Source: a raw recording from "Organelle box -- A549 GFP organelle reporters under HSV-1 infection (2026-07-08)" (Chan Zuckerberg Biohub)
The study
Live A549 human lung adenocarcinoma cells, each well carrying one GFP organelle marker (SEC61B, TOMM20, TOMM70, PEX3 or ATP1B3), were left uninfected or given mCherry-tagged herpes simplex virus 1 (HSV-1) at MOI 3, and imaged by spinning-disk confocal.

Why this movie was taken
It is one of 32 virus-treated fields (wells B4, C4) filmed with the PEX3 marker, alongside 18 uninfected control fields (A4, D4), as part of a collection pairing organelle reporters with label-free and viral signals. It was not chosen for what it shows and may be uneventful; fields of one well may overlap. Four panels show one field: top left, GFP-PEX3 (peroxisomes), a maximum projection that may not span the full cell depth; top right, label-free phase, one plane; bottom left, viral mCherry, which fills infected cells, one plane; bottom right, Hoechst (DNA), one plane. There are 7 frames, at 0, 3, 6, 9, 12, 15 and 18 h after virus addition; 0.351 µm per pixel. Contrast is fixed, fluorescence has gamma 0.7 and bright parts can saturate. Bleaching, drift and focus are uncorrected. Cells can move, divide or detach unseen between frames.

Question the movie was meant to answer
What, if anything, changes in the peroxisome signal, cell shape, nuclei and viral mCherry over 18 h after virus addition, and in which cells?

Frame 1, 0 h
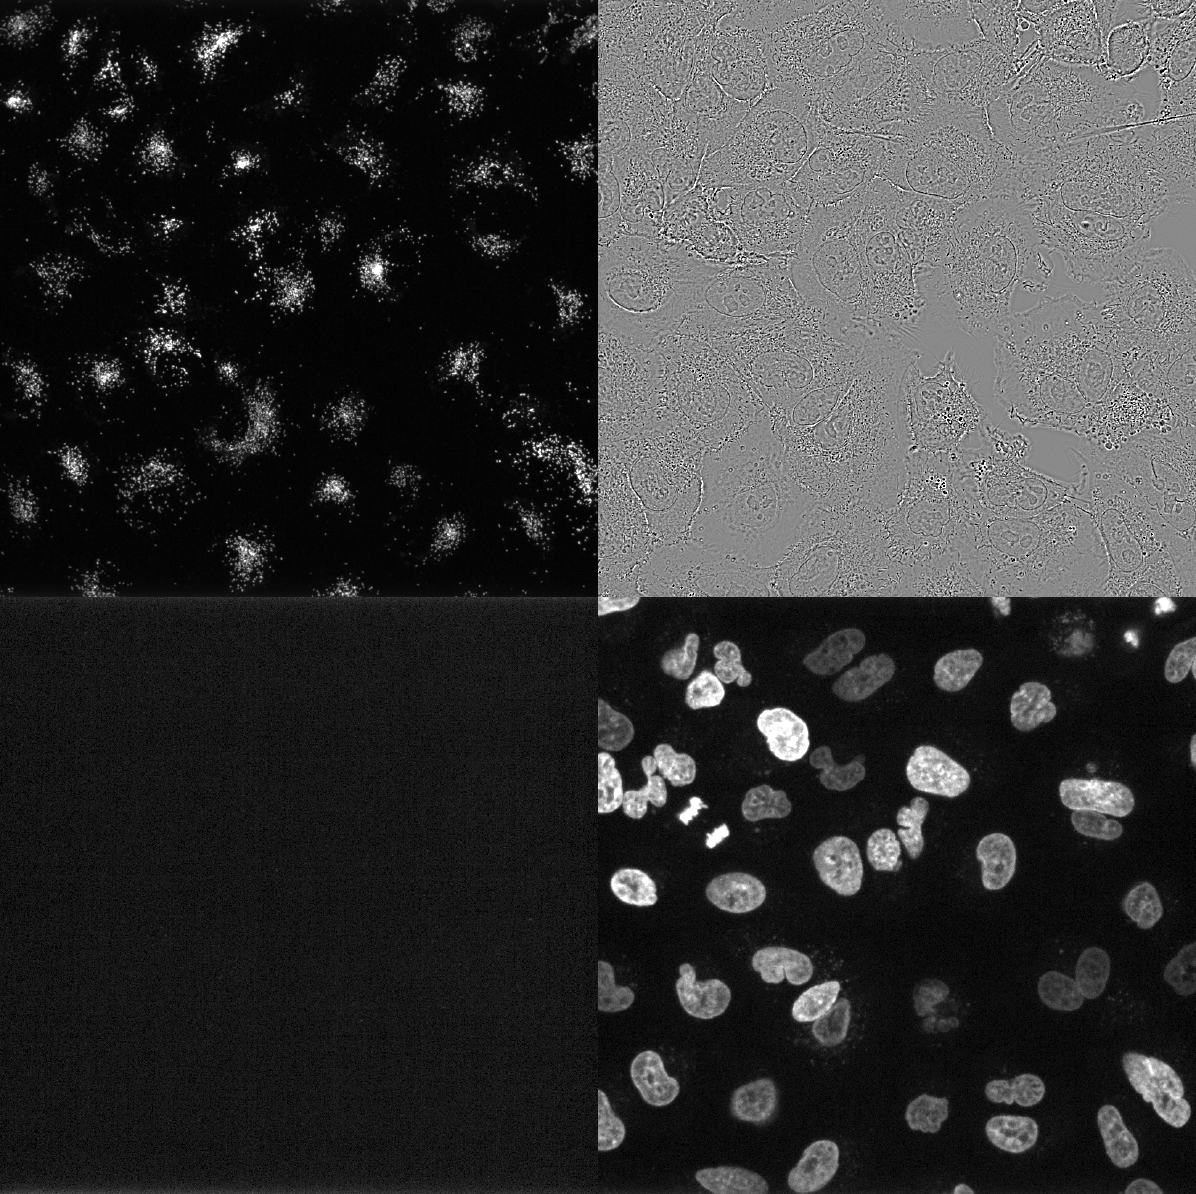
These are A549 lung epithelial cells in a nearly confluent sheet, and the experiment asks how HSV-1 reshapes them. GFP-PEX3 sits in the peroxisome membrane, where PEX3 helps insert other membrane proteins. Peroxisomes oxidise fatty acids, handle peroxide and, from other work, carry MAVS for antiviral signalling. HSV-1 delivers its DNA to the nucleus, where transcription and genome replication take place, so cells that express viral genes should later fill with mCherry.

At 0 h no cell shows mCherry above background. This fits virus that has only just been added, but cannot show which cells have taken up particles. Most cells are flat and spread, with clear nucleoli and a few gaps between neighbours. Their peroxisomes are separate puncta, densest beside the nucleus and sparser outward, probably reflecting microtubule-based positioning around the centrosome. GFP level varies between cells.

The culture is still cycling: one cell has two compact, parallel chromosome plates, so it is in anaphase, with its peroxisomes scattered around them. Many interphase nuclei are bean-shaped or lobed, and a contracted, granular cell beside a gap has a dim, fragmented-looking nucleus. Such irregularities therefore predate visible infection and cannot later be credited to the virus by themselves.

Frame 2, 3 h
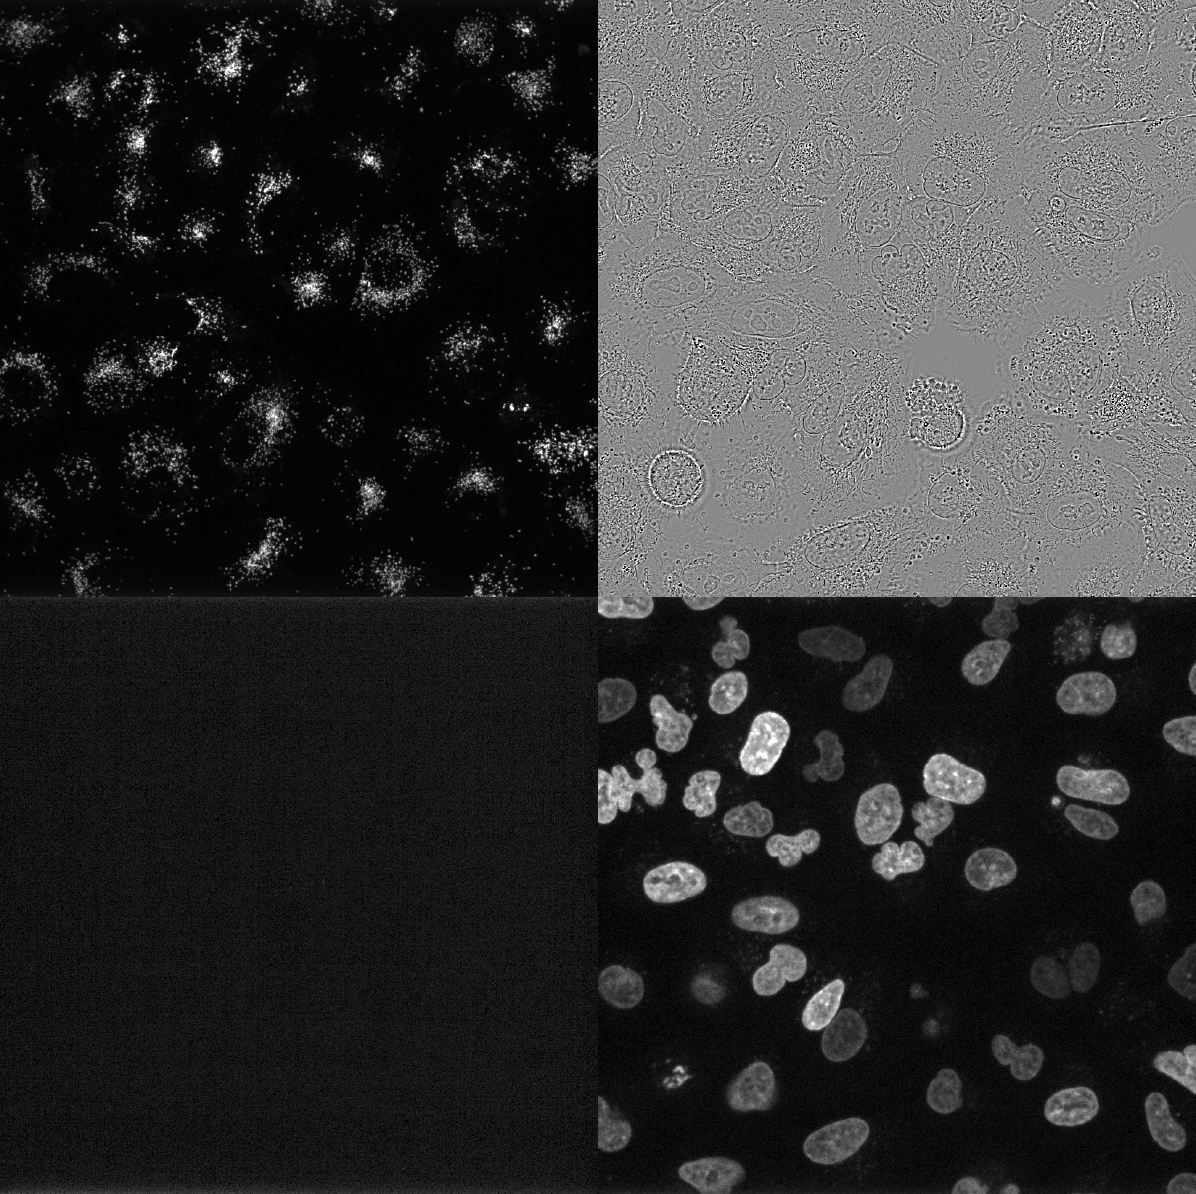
The cells still behave like an uninfected, cycling culture. No cell has mCherry above background, so viral expression is either not yet detectable or still absent; this does not rule out early viral transcription.

The anaphase cell has evidently finished dividing: its chromosome plates are gone, and small lobed nuclei nearby are probably its daughters. Near the lower left edge, another cell has rounded up, with clumped DNA and scattered peroxisomes. It is probably in mitosis, though one DNA plane cannot exclude early death. The contracted cell beside the gap has become a rounded, blebbed body with only faint DNA in the plane. Either it is dying, or it has rounded up enough to lift its nucleus out of the imaged plane while surface tension throws up blebs. Its contraction began before infection could be seen. Neighbours have spread into much of the gap.

In a cell near the centre, peroxisomes have spread from a tight juxtanuclear cluster into a ring around a now rounder nucleus, possibly through microtubule reorganisation. The flat cell to the left of the blebbed body keeps its peroxisomes as a crescent along one side of the nucleus, as at 0 h. Most cells keep separate puncta near the nucleus, so there is no field-wide peroxisome response.

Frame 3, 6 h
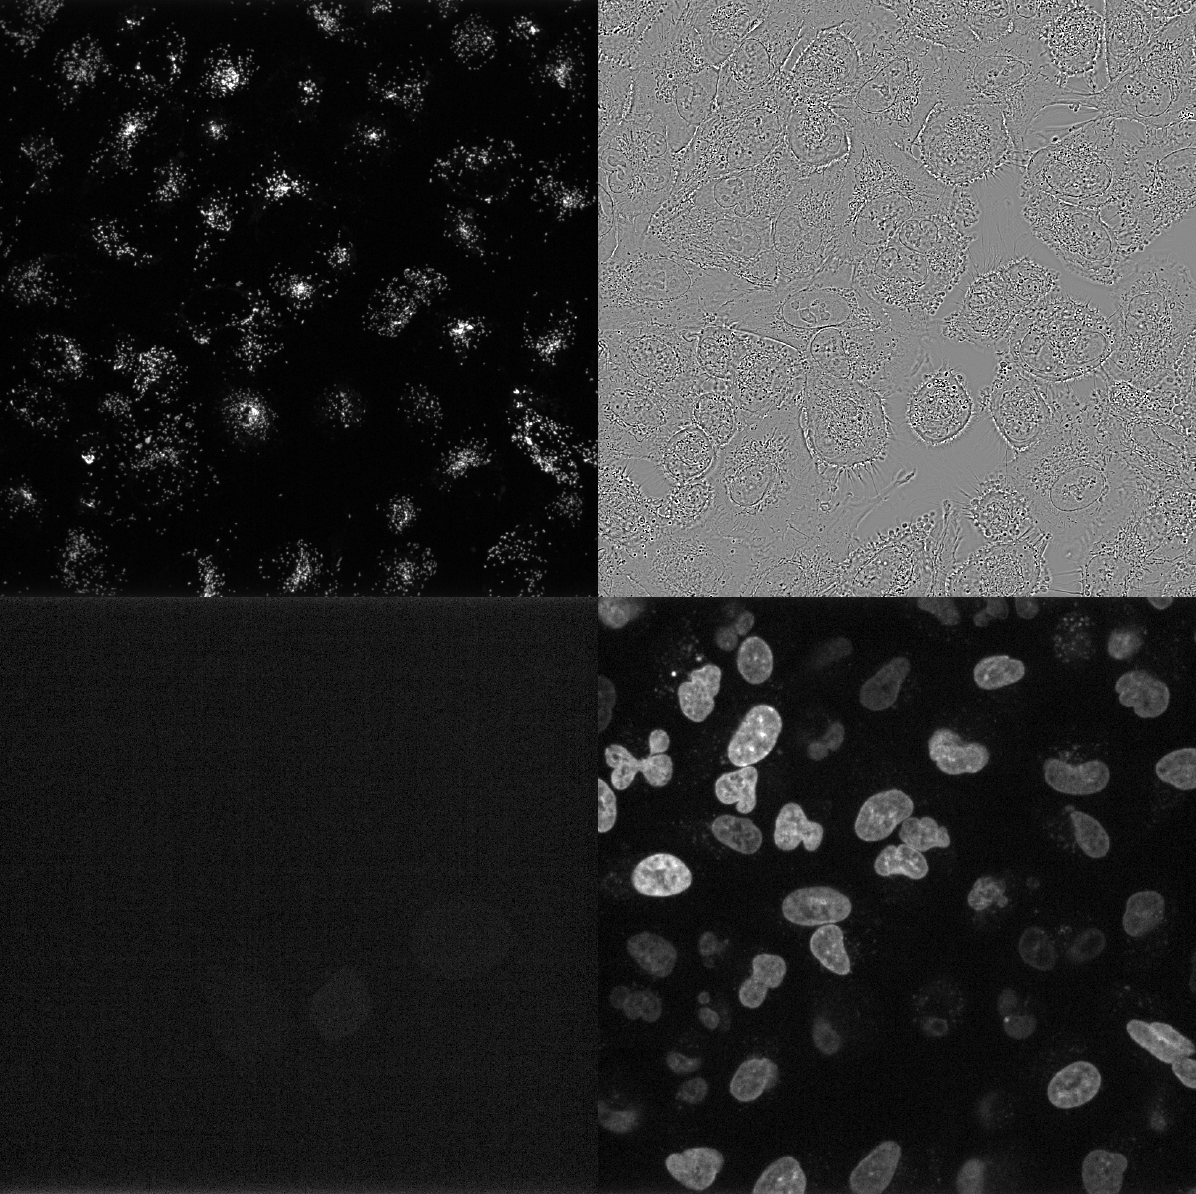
Infection is probably becoming visible: mCherry now faintly fills a rounded cell beside the gap, with weaker traces in the binucleate cell right of centre and in the rounded cell's left-hand neighbour. The rounded cell sits where the blebbed body was, so that body was probably a contracted living cell. Viral gene expression has apparently reached detection in these few cells, though thickening from rounding may help reveal it.

Many more cells have contracted, with scalloped edges and retraction fibres, and gaps are starting to widen. Uninfected control fields spread and close their gaps over the same interval, so this is not a general response to culture or imaging, although a field in a second virus-treated well was also still flat. HSV-1 is known to remodel actin and adhesions, but several contracted cells lack detectable mCherry, so infection below detection or signals from neighbours remain possible. The binucleate cell's DNA looks fainter and rim-weighted, perhaps early chromatin displacement by viral replication compartments, although focus also matters.

Peroxisomes remain punctate. In the left-hand neighbour, which has itself contracted, the crescent has gathered into one bright cluster, and the peroxisome-ring cell has contracted too, its nucleus now crumpled, so regrouping goes with shape change. The mitotic-looking cell has apparently yielded two small daughters.

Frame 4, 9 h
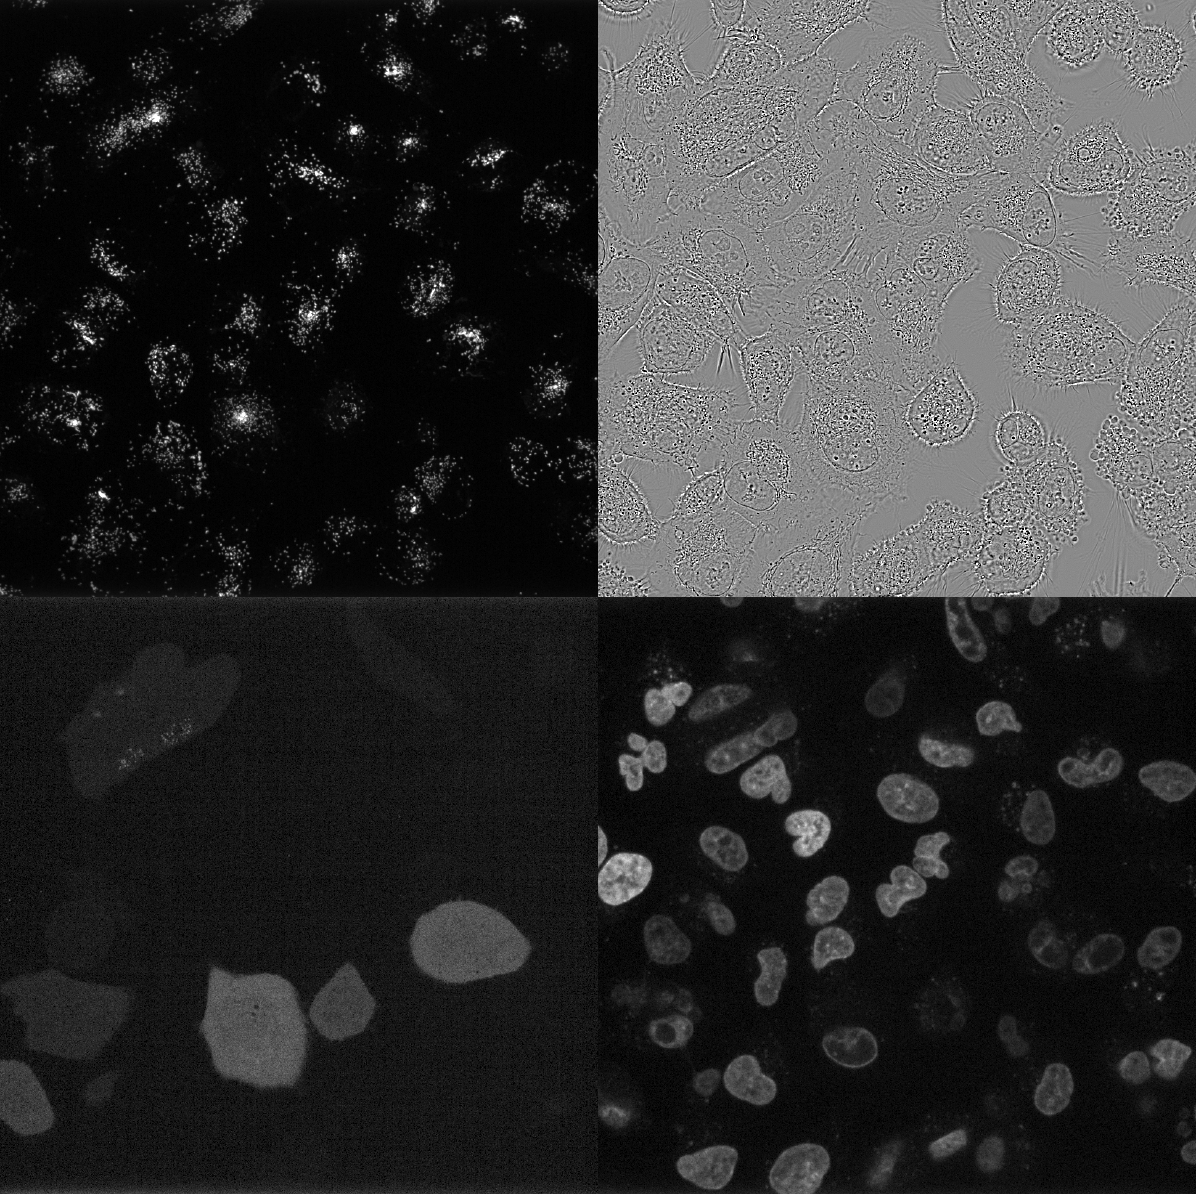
Viral gene expression is now accelerating, but cell by cell, and about a third of nuclei lie in mCherry-positive cells. The binucleate cell and its two infected neighbours hold much more mCherry, and the left-hand neighbour, well below the rounded cell at 6 h, now outshines it. mCherry has also appeared in several lower-left cells, one of them almost as bright as the rounded cell, and weakly at the top edge and in a large upper-left region. In that region, three nuclei appear to share evenly filled cytoplasm and one pool of peroxisomes, so it is probably a multinucleate cell. Onsets more than 3 h apart occur even at MOI 5 (PMC5671993), so this staggering probably reflects unequal dose and start times more than spread.

Both nuclei of the binucleate cell, the left-hand neighbour's nucleus and some in weakly positive cells now have dark interiors and DNA at the rim. This strengthens the case for replication compartments pushing host chromatin outward (PMC6832731), though one rim-weighted nucleus toward the upper right lacks detectable mCherry.

Contraction tracks mCherry level poorly: the left-hand neighbour, retracted at 6 h, has spread again while its mCherry surged, the already contracted peroxisome-ring cell shows only a trace, and many blebbed right-hand cells remain negative. Peroxisomes stay punctate, and the left-hand neighbour's are still gathered in one bright focus, but negative cells have tight clusters too.

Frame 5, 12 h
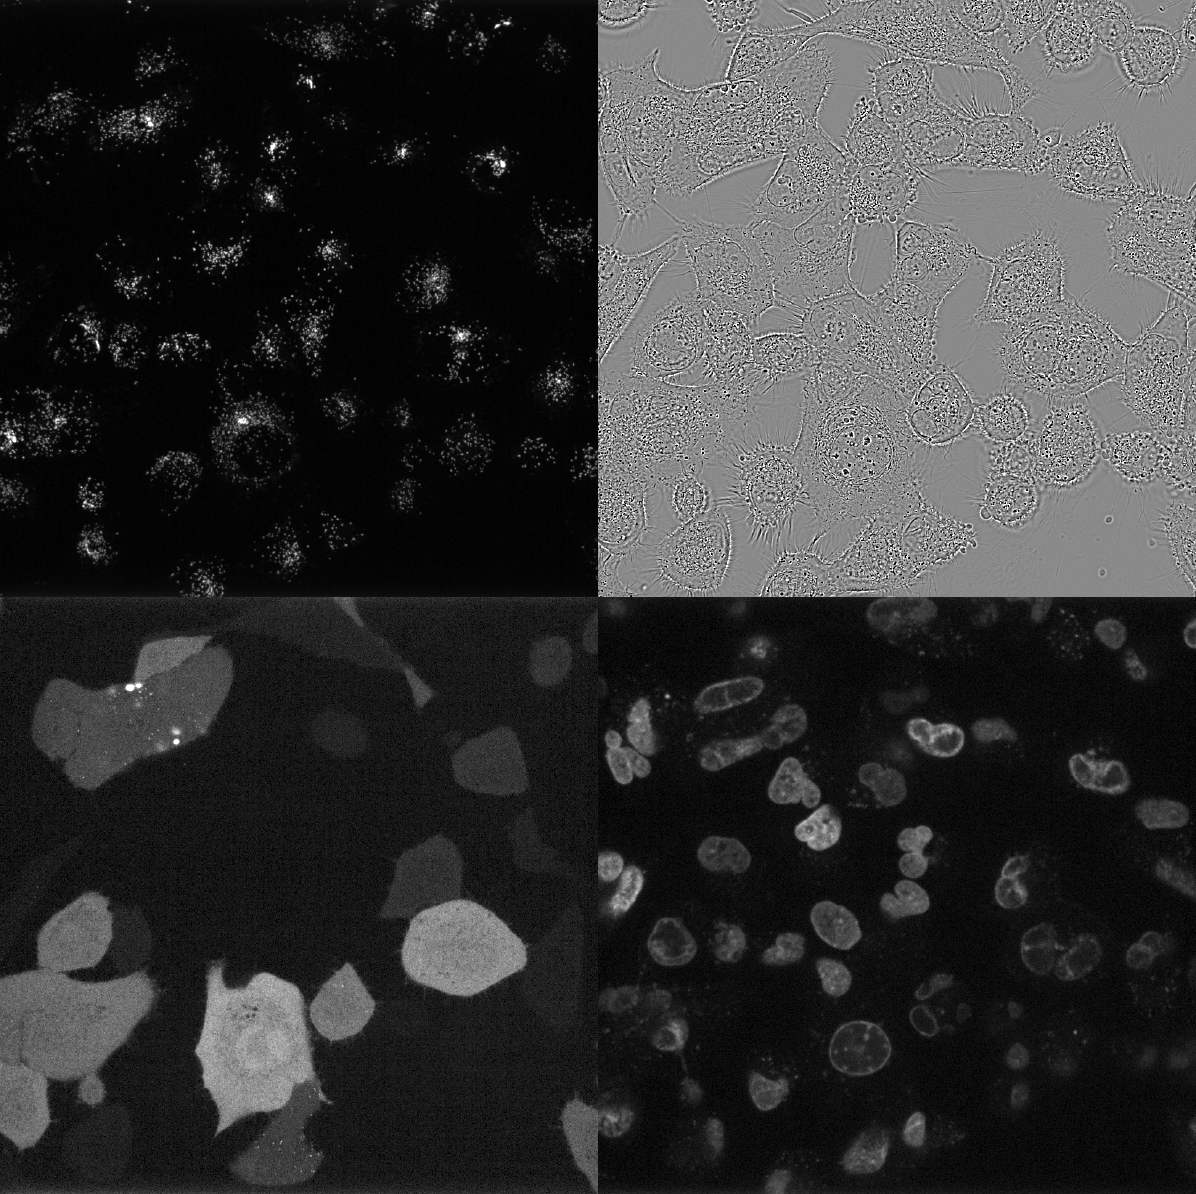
Infection has entered a productive phase in the early cells while many others begin viral expression, so more than half of nuclei now lie in mCherry-positive cells. The left-hand neighbour and binucleate cell are brighter still, two lower-left cells have risen steeply, and weak mCherry now marks several cells upper right and beside the binucleate cell. Those late starters could reflect low dose, delayed expression or secondary spread, which 3 h sampling cannot separate.

The left-hand neighbour's nucleus has become rounder and grown from about 240 to 370 µm² in section, with DNA in a thin rim and a few strands, as expected if replication compartments fill its interior. The upper-right cell whose nucleus was rim-weighted but mCherry-negative at 9 h is now positive, so chromatin reorganisation can come before the reporter is detectable.

In the left-hand neighbour, peroxisomes have partly dispersed into a ring around the swollen nucleus, with a bright focus left at its edge. The cell carried a nucleus-hugging crescent before it contracted, so re-spreading as well as nuclear crowding could explain this. Elsewhere they stay punctate. The sheet has opened further, but a spiky, contracted lower-left cell still lacks mCherry.

Beside the multinucleate upper-left region, a cell without mCherry at 9 h now has about four fifths of its level across a thin seam, an early hint of fusion or simply a second infected cell. Bright mCherry spots in that region could be aggregates or lysosomal material.

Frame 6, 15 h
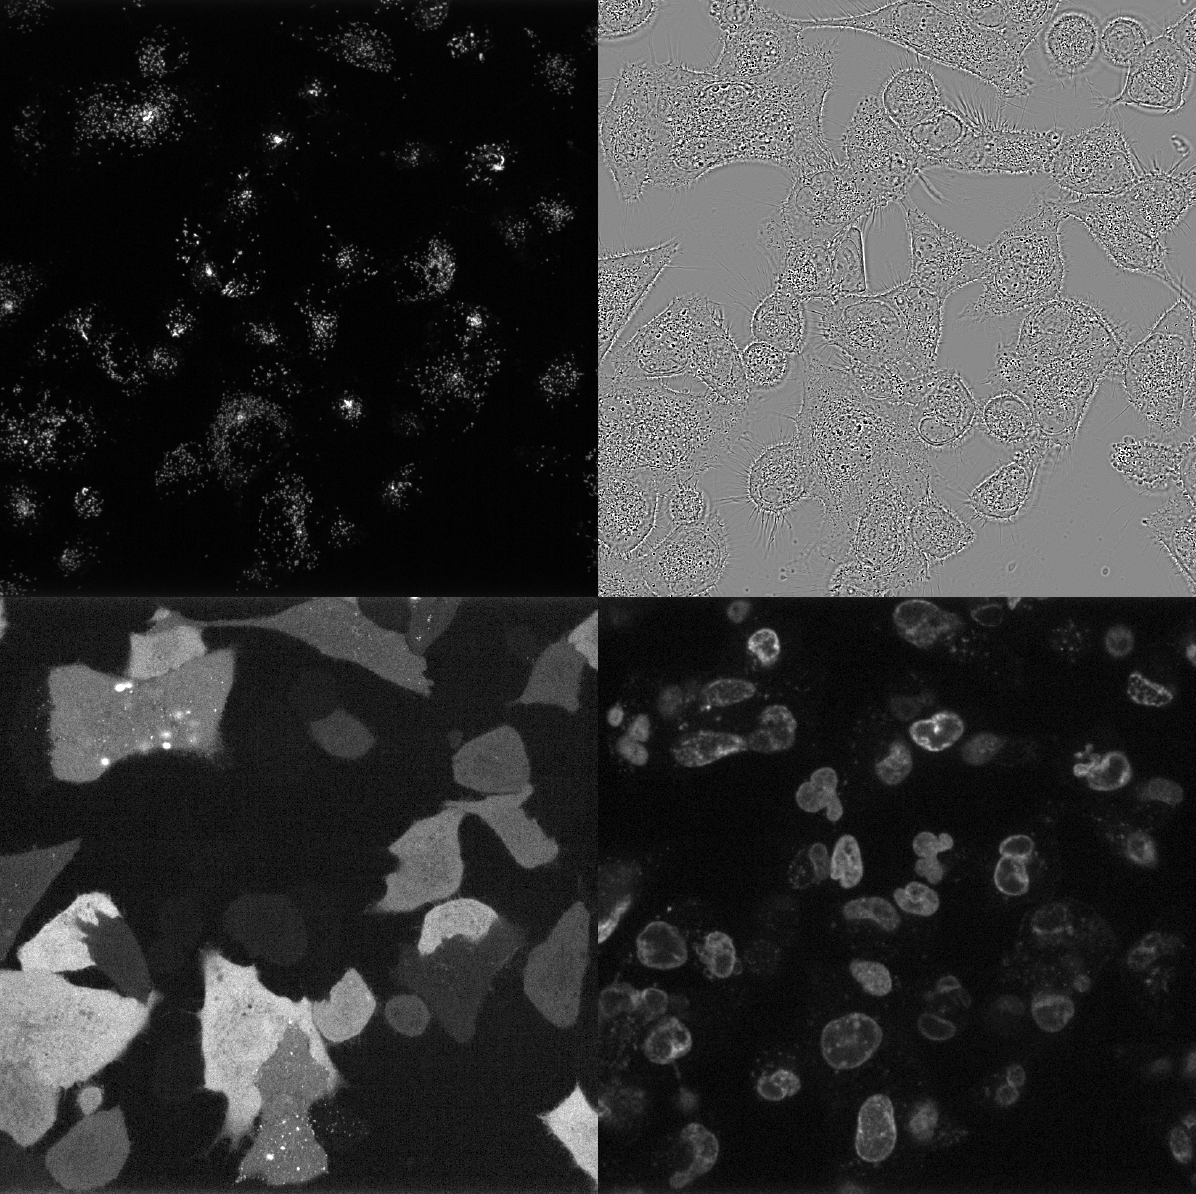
Viral expression keeps building and has spread through most of the sheet, with about four fifths of nuclei now in mCherry-positive cells; the centre lags, with one weakly positive cell and others at or near background. The long cell at the top edge, the right-hand cells and a triangular left-edge cell have risen clearly, while the lower-left cells and the left-hand neighbour are among the brightest. The spiky lower-left cell now has a first faint trace, with rim-weighted, lobed DNA.

Many bright and dim cells meet at sharp, jagged borders, so their cytoplasms have not visibly mixed, which argues against fusion at those contacts. In the upper-left region, however, the seam has gone, mCherry is level from edge to edge and the neighbour's peroxisomes have joined the central pool, so these cells have probably fused. The binucleate cell's bright area has shrunk to a crescent beside a dim cell, probably because a formerly contracted right-hand cell has spread across it in this plane.

The left-hand neighbour's peroxisomes form a diffuse arc around the nucleus with a smaller bright focus, while its DNA looks more granular with a less empty interior; chromatin change or focus could explain this. Coarse, scattered peroxisomes also appear in a central cell at the mCherry detection limit, which may be infected too, so it is no clean negative comparison. In the upper right, one infected cell's chromatin has condensed into coarse, bright strands. Some right-hand cells have spread again, so contraction is partly reversible.

